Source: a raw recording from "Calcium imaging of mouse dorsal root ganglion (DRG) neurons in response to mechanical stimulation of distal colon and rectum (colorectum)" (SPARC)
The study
The authors keep ganglia connected to the colorectum ex vivo and record neuronal responses to distension, mucosal shear and chemicals applied to the colorectum, to characterise colorectal afferents and locate them across thoracolumbar and lumbosacral ganglia.

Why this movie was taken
It is one of many recordings made ganglion by ganglion and stimulus by stimulus. It shows the L2 ganglion of a male mouse, 26.4 weeks, zymosan group (not explained in the record). VGLUT2 sensory neurons express GCaMP6f (brighter when calcium rises). Stimulus, read from the file name: fluid flow along the colorectal lining; onset times are not recorded. Only a small share of a ganglion's neurons serve the colon. Top panel: widefield fluorescence, reduced in size. Bottom panel: same field, aligned, each spot's rise over baseline relative to its surroundings (black none, white 4%), lightly smoothed. It hides field-wide changes; focus shifts, movement or debris can light it up, and rings or crescents are probably dust. 175 frames, 0 to about 35 s (timed from other recordings); one frame in 12 kept, so brief events can be missed. Scale not recorded.

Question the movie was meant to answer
Do any neurons in this ganglion change calcium during mucosal shear, and if so, where and when?

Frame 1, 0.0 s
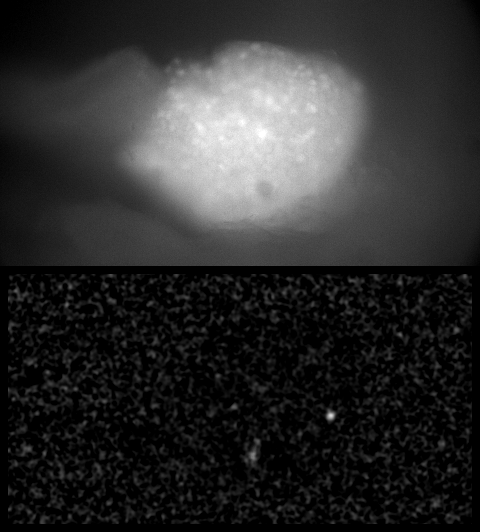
The L2 ganglion holds the cell bodies of sensory neurons, each with an axon that splits toward the periphery and the spinal cord; a nerve or root, out of focus, leaves it on one side. Colonic afferents from L2 typically reach the gut through the lumbar splanchnic nerves. When flow shears the mucosa, mechanically gated channels in their endings can trigger spikes. Spikes that invade the soma open voltage-gated calcium channels, and GCaMP6f brightens within a fraction of a second, then fades more slowly. The experiment asks which few of these VGLUT2 neurons shear recruits.

Most of the ganglion is at rest: its packed somata glow at differing steady levels, reflecting indicator content, resting calcium and depth, and few rise above baseline. One compact, soma-sized spot inside the edge farthest from the nerve is already clearly above its baseline, so this is probably a neuron with raised calcium. Whether flow has begun is unknown, so it could be spontaneously active, as colonic afferents can be after inflammation, if zymosan was used that way here. A fainter, elongated patch borders the dark round spot low in the ganglion; its irregular shape suggests shifting debris or shadow more than a neuron.

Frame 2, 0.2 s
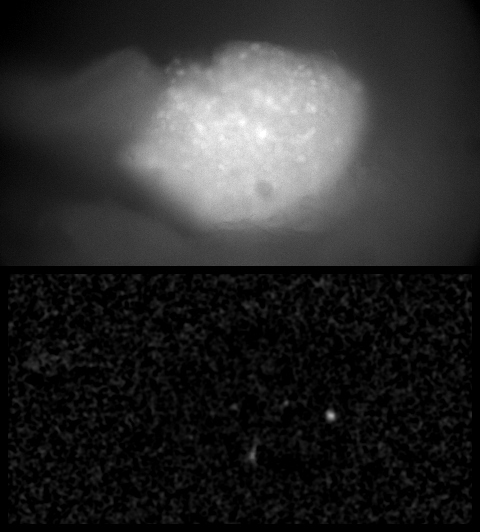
The same single neuron, inside the edge farthest from the nerve, still holds its calcium above baseline, and no other cell has clearly joined it. Its spot keeps its place, its soma-like size and roughly its brightness, so it is not one-frame noise, though an object lying still there could look the same. Over 0.2 s, GCaMP6f cannot separate ongoing firing from the slow tail of an earlier burst, because calcium leaves these large somata slowly; a fall in later frames would favour the tail.

A tiny spot between this neuron and the centre of the ganglion is barely above the flicker, so it is only a candidate. The patch beside the dark spot has narrowed into a streak along one side, which supports a moving edge or shadow over a cell body. The rest of the ganglion remains quiet, with no sign of shear recruiting a group of afferents.

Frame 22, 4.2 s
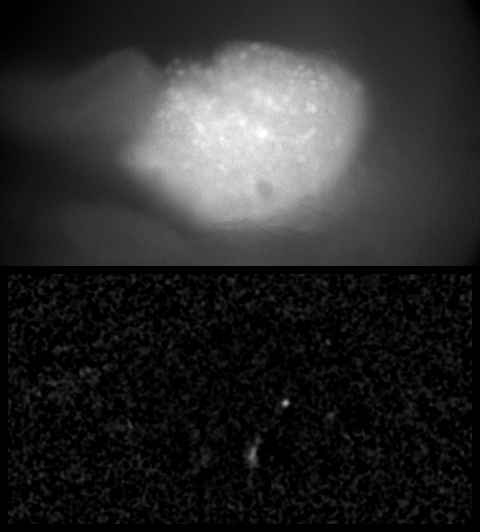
The first neuron is returning toward rest while a second one loads with calcium. The cell inside the far edge stays bright until about 1.6 s, is down to half by about 3.3 s and keeps a little under a third of its starting rise at 4.2 s. That favours the tail of an earlier burst: firing probably slowed or stopped, and pumps, ER and mitochondria are clearing the calcium. A lasting object in that spot is now less likely.

The tiny candidate nearer the centre now looks like a real responder, since it brightens in place almost from the start, with a short pause near 1.4 s, to a compact spot about 3% above baseline by 4.2 s. A climb over seconds is slower than GCaMP6f's response to one spike, so repeated spikes are probably adding calcium faster than it is removed. Shear could drive this, but with onset unknown, so could spontaneous firing. The two cells' opposite courses argue against one shared response.

The streak by the dark spot nearly vanishes at 2.8 s and then returns, which fits tissue movement better than calcium.

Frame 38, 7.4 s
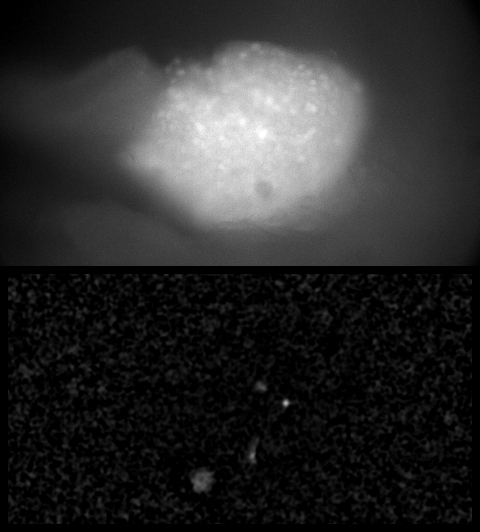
A second neuron, between the first cell and the centre, holds a calcium plateau while other cells probably join it. It stays about equally bright in the same place for over 3 s, which fits repeated firing whose calcium entry balances clearance, although slow clearance could contribute. The first neuron, inside the far edge, has sunk into the background, consistent with its burst having ended.

A fainter patch nearer the centre emerges around 5.2 s and strengthens slowly, so a third neuron is probably starting to load with calcium. Between 6.8 and 7.4 s, a broad, ragged patch appears near the ganglion's lower margin. Its quick onset fits a burst of spikes, and its size, several times the second neuron's spot, could reflect a large or deep, blurred soma; drifting debris remains possible until its decay is seen.

These staggered onsets could reflect different shear thresholds or unrelated spontaneous firing. The streak by the dark spot persists and still looks like movement.

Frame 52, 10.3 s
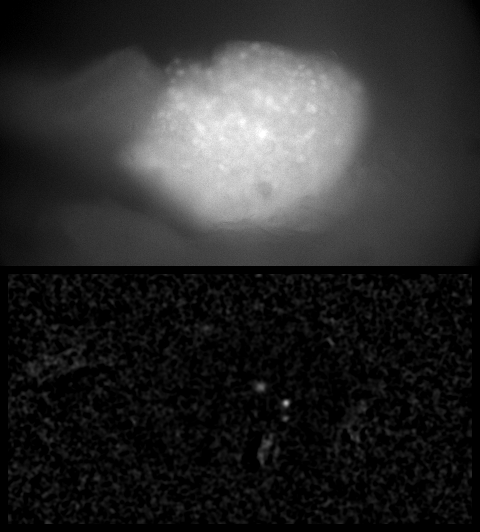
The cell probably behind the broad patch near the lower margin fires a brief burst and recovers, while the two slower responders stay loaded. Its signal peaks at about 7.8-8.6 s, halves within about a second and has nearly gone by 9.9 s, without leaving its place. Its edges fade out gradually and it is about three times as wide as the other active somata, which suits a deep or large, blurred cell. The staying in place favours a calcium transient over drifting debris, and the other somata do not lose sharpness meanwhile, which argues against a focus shift. Spike-driven entry probably stopped, letting clearance win.

The second neuron holds its plateau, now for about 6 s, so sustained firing looks more likely than slow clearance alone. The third, nearer the centre, becomes rounder and brighter by 10.3 s, supporting a real neuron. A small spot beside the second neuron first appears at about 10.1 s and is clearer at 10.3 s, just as the tissue moves: the nerve's edge lights up and the signal beside the dark spot switches sides. It is therefore only a candidate. Brief and sustained responses could reflect different afferent types, but their link to shear remains unproven.

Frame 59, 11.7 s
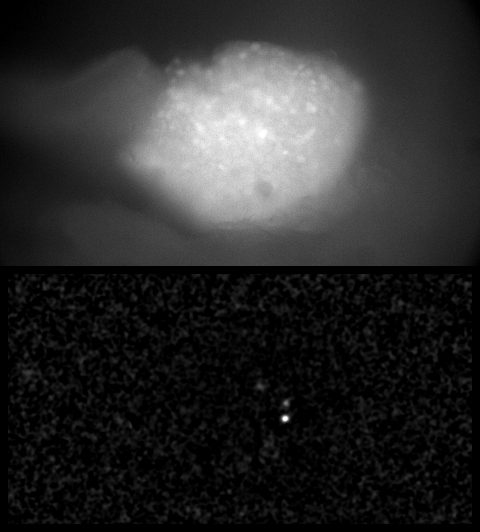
A fourth neuron, beside the second, loads strongly with calcium, settling the doubt about the candidate at 10.3 s. Its soma brightens in place, matches the second neuron by about 10.7 s, and from 10.9 s is the ganglion's strongest responder, about 7% above baseline at 11.5 s. It stays bright as the movement signals at the nerve and dark spot fade, so calcium explains it better than tissue shift. A climb over more than a second suggests a train of spikes, with entry outpacing clearance.

Meanwhile the second neuron holds its plateau until about 11.3 s, then dims by roughly a quarter, and the third weakens slightly by 11.7 s, so firing has probably slowed in both, through adaptation or a weaker drive. The fourth cell's glow could exaggerate its neighbour's fall, since signals are measured against surroundings. This handover suggests individually timed firing, not one shared onset, and does not show that shear drives it.

A crescent-edged patch near the nerve exit appears at 10.5 s and fades within about a second; dust or movement is likelier than a neuron.

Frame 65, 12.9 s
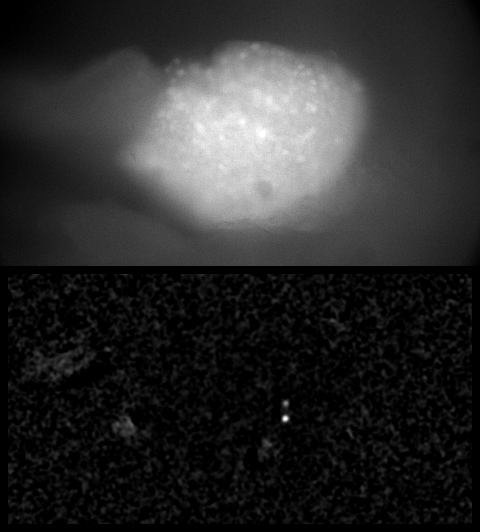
The third neuron, nearer the centre, clears its calcium and returns close to rest, leaving its two neighbours as the only convincing active cells. Its spot fades steadily from about 11.3 s and is lost in the background by 12.9 s, a decline over nearly two seconds that fits firing having stopped while pumps and internal stores removed calcium.

The fourth neuron remains the strongest, but its calcium is not level: it falls by about a quarter between 11.5 and 12.5 s, then turns upward by 12.9 s. Spikes that slacken and then quicken would do this, with entry first losing to clearance and then overtaking it. The second holds a lower, fairly constant level instead of continuing to fall; reduced but continuing firing would explain this, although slow clearance remains possible. Their different courses still suggest separate inputs or degrees of adaptation.

From 12.5 s the nerve lights up broadly, then the ganglion's corner beside it, while the signal around the dark spot shifts again. These joint, irregular changes suggest tissue movement, not newly recruited neurons, and do not establish when flow began.

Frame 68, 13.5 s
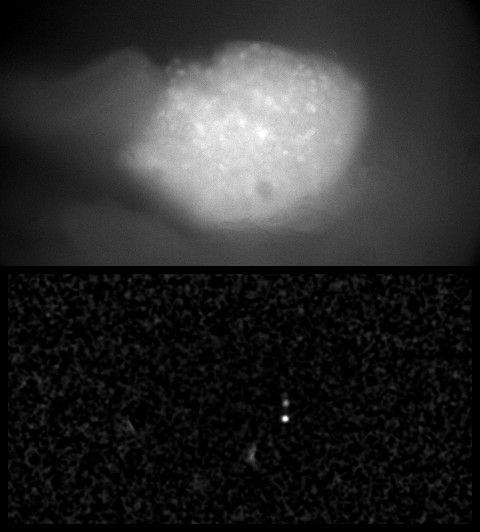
The fourth neuron loads again and by 13.3 s regains the height of its first peak, so its dip was a lull and not the end of its response. A fresh run of spikes explains a rise of this size within about half a second better than slow clearance, which can only lower calcium. The second cell brightens a little at the same moment and slips back by 13.5 s; a shared drive is possible, but so small a change could be noise or movement. Neither has started the kind of steady decline that ended the third cell's response.

Meanwhile the tissue shifts again. The nerve's glow is gone by 13.3 s, the patch at the ganglion's corner shrinks to a thin, straight edge after 13.1 s, and the signal by the dark spot jumps to its other side. Such linked, sub-second changes suit movement better than somatic calcium. The two active cells hold their place throughout, which strengthens the case that their signals are real. The motion could come from flow or gut contraction tugging the attached nerve, but that is a guess. No new neuron is clearly recruited.

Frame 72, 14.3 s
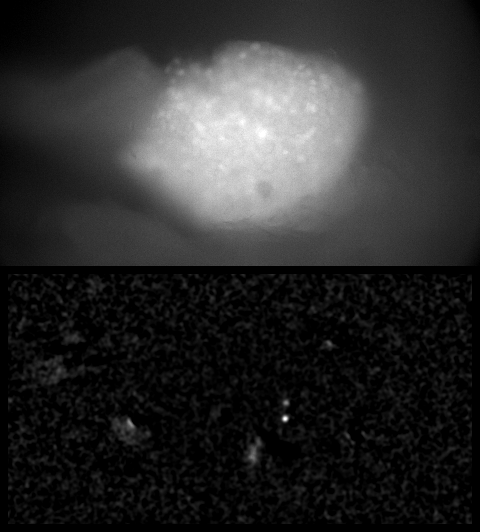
The fourth neuron may be starting to lose calcium: its soma stays the ganglion's strongest signal but looks slightly dimmer from about 14.1 s, and the second cell, beside it, softens a little too. Slower firing would let pumps and internal stores outpace calcium entry. However, both dips coincide with another tissue shift, so a small focus change could dim neighbouring cells together; only a continued fall would show that the bursts are ending.

The shift repeats the earlier pattern. The ganglion's corner by the nerve lights up around a sharp edge by 13.9 s, the nerve glows patchily by 14.1 s, and the streak by the dark spot broadens with a darkened area beside it. The recurrence suggests intermittent tugging, perhaps from flow or gut contraction.

A tiny spot appears at 14.1 s among the distinct somata toward the far edge and persists at 14.3 s. It could be a newly recruited neuron, but its timing with the movement leaves it only a candidate.

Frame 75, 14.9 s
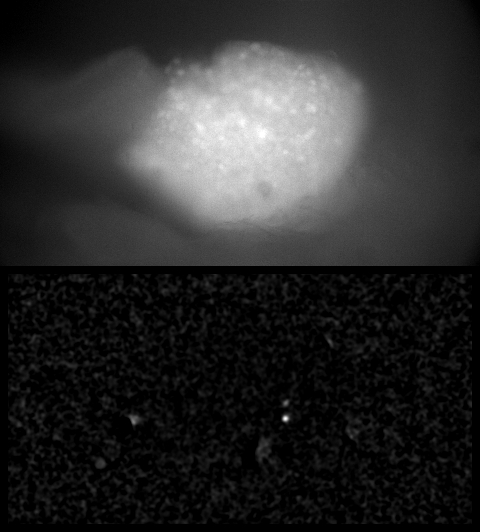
The fourth neuron's fall levels off: it keeps about three-quarters of its 13.3 s peak from 14.3 to 14.9 s, so spikes are probably still replacing much of what pumps and internal stores remove. The second neuron, beside it, stays above baseline but looks slightly fainter by 14.9 s. Its firing may be waning, although the change is small and the tissue is moving.

The ganglion swings back from its last displacement: the nerve's glow is gone by 14.7 s, and by 14.9 s signal and darkening have traded sides at both the ganglion's corner and the dark spot. Calcium in a fixed soma would not do this. The candidate toward the far edge fades by 14.7 s and returns as a thin, slanted streak, so it was probably a moving edge, not a newly recruited neuron. A faint round spot appearing at 14.7 s lies outside the ganglion, below the nerve, where debris or dust is likelier than a sensory soma. No new neuron is convincingly recruited.

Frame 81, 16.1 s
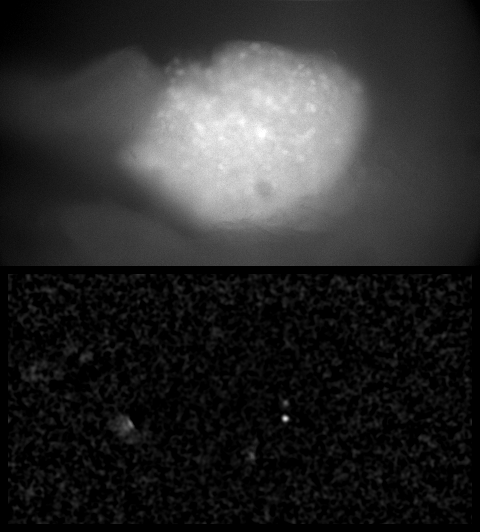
Both active neurons have stepped down but stay loaded. The fourth, now active for more than 5 s, levels off at about two-thirds of its peak; the second, beside it, drops further by 15.3 s and then holds at just over half of its early plateau. The tissue settles briefly at 15.5 s, when the signals at the nerve, the ganglion's corner and the dark spot nearly vanish, yet both somata stay lit in place. Their signals therefore do not depend on displacement. Levels that fall and then hold suggest slower firing in which calcium entry again balances clearance, through adaptation or a weaker drive. Slow clearance alone would keep falling, though one second of level signal is short, especially for the second cell.

A new displacement starts by 15.9 s: the corner lights up on the opposite side of its sharp edge, with faint patches along the nerve. Return of this pattern every 1.5-2 s could reflect pulsing flow or a pump, but that is a guess. The streaks toward the far edge and the round spot below the nerve disappear, supporting artefact. No new neuron is recruited.

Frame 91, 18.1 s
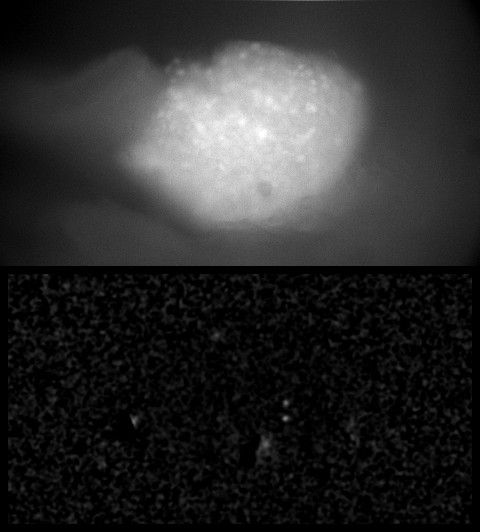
The fourth neuron sheds about half of its calcium while the second, beside it, stops falling. The fourth recovers slightly to about 16.7 s, then dims from 17.1 s, and by 18.1 s the two are similarly bright; slower firing would let pumps and internal stores outpace calcium entry. The fall begins while movement signals are almost absent, so a focus change is a poor explanation. The second holds its level and looks at most slightly brighter from 17.1 s. Its firing has probably continued, since slow clearance would have kept lowering it, but so small a rise does not show a new burst, and its neighbour's fading can make it look brighter against its surroundings. Their different courses again suggest independently timed firing, not a shared surge, although which, if either, shear drives remains unknown.

Another displacement builds from 17.5 s, and by 18.1 s signal and darkening trade sides at the corner and the dark spot. A faint spot by the notch in the ganglion's margin is only a candidate neuron, as an edge could shift there.

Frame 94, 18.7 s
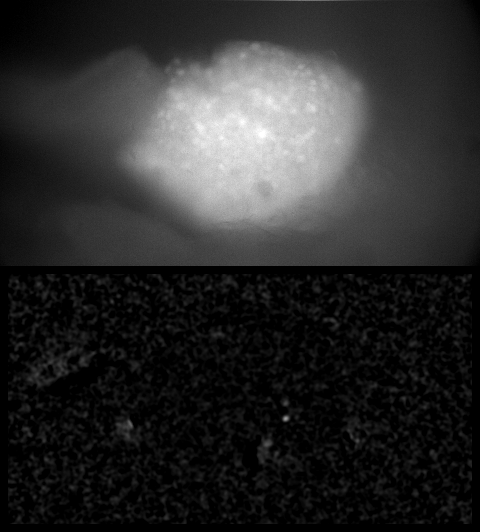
The second and fourth neurons, lying side by side, part ways again. The fourth, nearer the dark spot, stops losing calcium and begins to rise, brighter by 18.7 s, while the second, farther from that spot, fades from 18.3 s to about half its partner's brightness. Spikes are probably adding calcium to the fourth once more, while firing has slowed or stopped in the second, letting pumps and internal stores win. A focus change would probably dim both, so the divergence supports separate activity, although 0.6 s of moving tissue cannot establish a lasting end to the second cell's response.

The nerve lights up from 18.5 s with a dark band along it, and the ganglion's corner signal vanishes, then returns on the other side of its edge, as in earlier displacements. The candidate by the notch fades into a faint smear by 18.7 s, which weakens the case for a neuron. Thin curved lines toward the far edge look like shifting edges, so no new cell is convincingly recruited.

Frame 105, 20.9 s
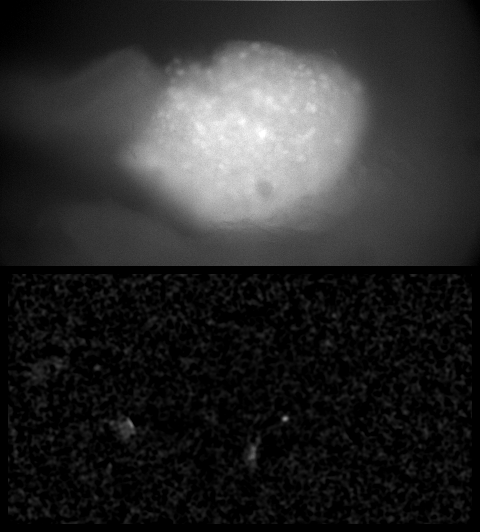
The fourth neuron fires a renewed burst while the second clears most of what calcium it has left. The fourth, nearer the dark spot, nearly doubles its signal from 18.1 s to a peak at about 19.5 s, loses half of it by 20.5 s and is rising slightly again at 20.9 s. Clearance cannot raise calcium, so a fresh run of spikes probably loaded the soma before firing slackened. The peak spans a near-still moment at 19.7 s, when it stays bright in place, so movement is a poor explanation. Rises separated by lulls suggest bursting or a fluctuating drive, not one smoothly adapting train.

The second keeps less than a third of its plateau at 19.5 s and only a trace by 20.9 s, through several tissue positions: its firing has stopped or become too sparse to keep up with clearance. The fourth is left as the only convincingly active neuron.

The nerve lights up again at 19.5 s, only 0.8 s after 18.7 s, and the corner returns at 20.9 s as signal crosses to the other side of the dark spot. This irregular timing weakens my earlier suggestion of a 1.5-2 s rhythm. A faint speck by the nerve at 20.9 s is too brief to call a neuron.

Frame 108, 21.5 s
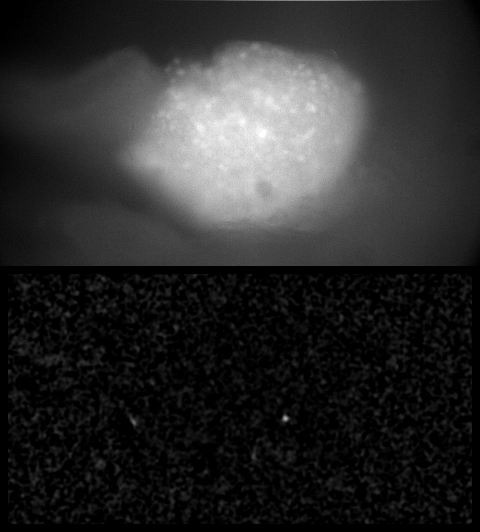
The one neuron still convincingly active, nearer the dark spot, loads with calcium once more: its soma brightens in place from the low point at 20.5 s and looks fuller by 21.5 s, though not as bright as at 19.5 s. The gain continues as the movement signals fall away, so tissue displacement does not easily explain it. A further group of spikes, briefly outpacing pumps and internal stores, is the likelier cause, and another small rise after a lull fits a cell firing in repeated bursts. Its partner shows no remaining signal above the background.

The tissue swings back: the corner's patch is gone by 21.3 s and returns as a thin slanted edge at 21.5 s, while the nerve's glow fades and the streak by the dark spot almost disappears. The speck by the nerve vanishes with them after 21.1 s, so it was probably movement or debris. Shear recruits no visible new neuron here.

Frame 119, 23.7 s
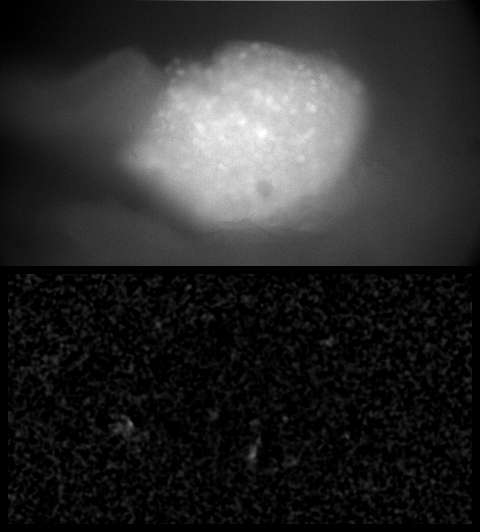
The last convincingly active neuron loses more than half of its remaining calcium, leaving the ganglion near rest. Its soma, near the dark spot, is still bright at 21.9 s, dims in place by 22.3 s, holds through 22.9 s and falls again to a faint spot by 23.7 s, at about 40% of its 21.5 s level. The fall continues while the tissue moves one way, settles and moves back, so a focus change is a poor explanation. A decline over about two seconds resembles the third cell's and suggests that spikes have slowed or become sparse, letting pumps and internal stores win. Adaptation, a weaker stimulus or a lull in spontaneous firing could each cause this; without the flow times, they cannot be separated.

The tissue shifts meanwhile: the corner's signal peaks at 21.9 s, vanishes by 22.5 s and returns on the other side of its edge by 23.7 s, as the signal by the dark spot also switches sides. Faint patches near the centre and toward the far edge at 23.7 s coincide with this shift, so no new neuron is convincingly recruited.

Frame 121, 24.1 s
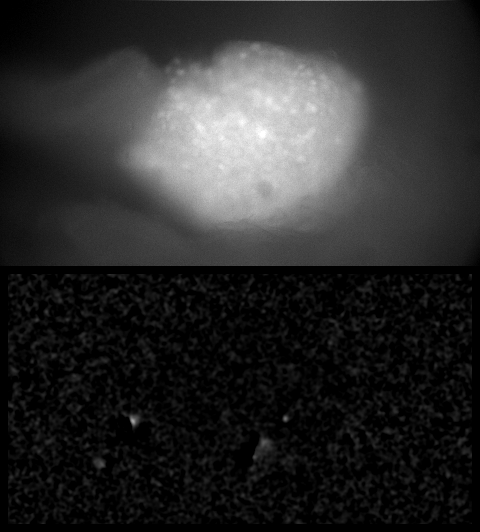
The neuron near the dark spot loads again. Its soma is faint at 23.7 s, slightly stronger at 23.9 s, and a compact, clearly brighter spot in the same place by 24.1 s. A rise this quick fits a fresh group of spikes opening voltage-gated calcium channels, so the earlier fall was probably another lull and not the end of its activity. The jump coincides with a tissue shift, so a small focus change could add to it; however, a similar shift at 21.9 s came while this cell was dimming, so displacement alone does not brighten it.

By 24.1 s, signal and darkening trade sides at the ganglion's corner and at the dark spot. The round spot below the nerve also returns, again with movement and outside the ganglion, which supports debris or dust. The faint patches near the centre and toward the far edge fade, so no new neuron is convincingly recruited.

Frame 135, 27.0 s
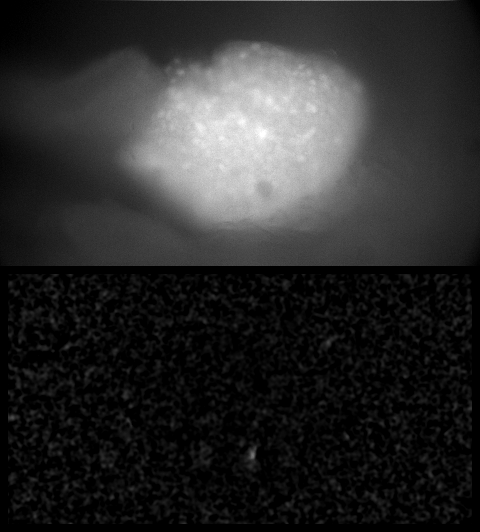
The neuron near the dark spot does not sustain its calcium rise, and the ganglion is now close to rest. Its soma is brightest at about 24.3 s, fainter by 24.7 s and lost in the background by 25.1 s. This is quicker than its earlier two-second decline, as a few spikes instead of a long train would give; in other mouse ganglia, GCaMP6f resolves single spikes at up to 4 Hz (PMC6513768), so the indicator can follow such a brief event. A still smaller rise returns in the same place at about 25.9 s. It coincides with a shift at the dark spot, so it is weaker evidence, but it would fit the same cell firing in ever smaller groups of spikes.

At 26.6 s the tissue is nearly still and no soma stands out, so firing in the earlier responders has stopped or become too sparse to detect. By 27.0 s the signal has crossed the dark spot again, and a faint elongated patch toward the far edge appears with it, so movement is likelier than a new neuron. Without the flow times, this quiet could mean adaptation, the end of the stimulus or a pause in spontaneous firing.

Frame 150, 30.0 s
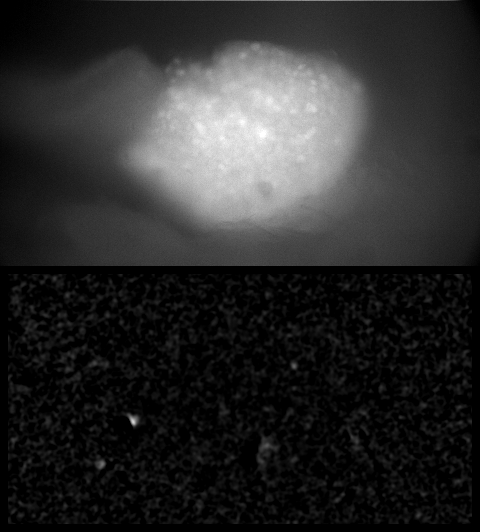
The ganglion stays close to rest, though one more neuron is probably loading with calcium. A tiny compact spot between the centre and the far edge, on the side of the second neuron away from the dark spot, emerges from about 29.0 s, is clear by 29.4 s and peaks at about 29.8 s, roughly 2% above baseline. No earlier responder lay there, so this would be a new cell. Over that interval the tissue swings from one side to the other, so holding its place favours calcium in a soma over a moving edge. A short train of spikes could explain a rise over nearly a second, but it remains a candidate until its decay is seen.

At 28.6 s, with the tissue nearly still, no soma stands out, so earlier responders are silent or firing too sparsely to detect. The fourth neuron's site then shows a very weak flicker at about 29.6 s. The strongest signals are movement: the corner by the nerve lights up at 28.0 s and more brightly at 30.0 s, each time as the signal crosses the dark spot. The spot below the nerve returns with the second shift, again pointing to debris or dust. A late, isolated response would not show whether flow continues.

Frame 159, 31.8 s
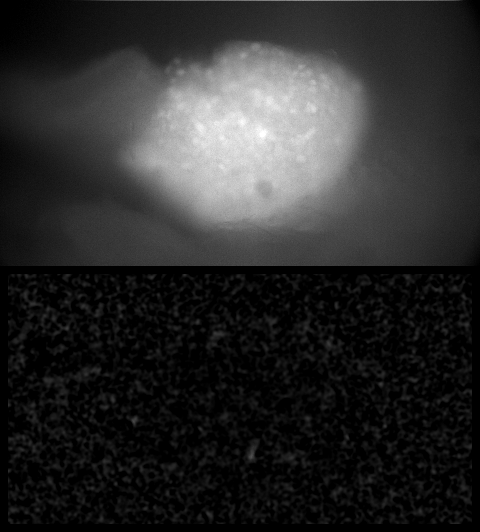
The late responder, between the centre and the far edge, clears its calcium, and the ganglion returns to rest. Its tiny spot stays in place and fades smoothly: half of its peak is gone by about 30.8 s, and little is left by 31.8 s. A decline of this length, after a rise of about a second, resembles the earlier neurons' clearance, so a short train of spikes in a real soma is probable. The corner by the nerve and the spot below the nerve also fade from 30.2 s, as the tissue eases back, so movement is not fully excluded. However, comparable shifts at 21.9 and 24.1 s lit the corner without lighting this soma, which makes calcium the better explanation.

With the tissue nearly still at 31.4 s, no earlier responder stands out: these neurons are silent or firing too sparsely to detect. A faint patch by the notch at 31.2-31.4 s dims by 31.8 s, near where an earlier candidate failed, so a shifting edge is likelier than a recruited neuron. By 31.8 s the weak signal has crossed the dark spot again, which is movement.

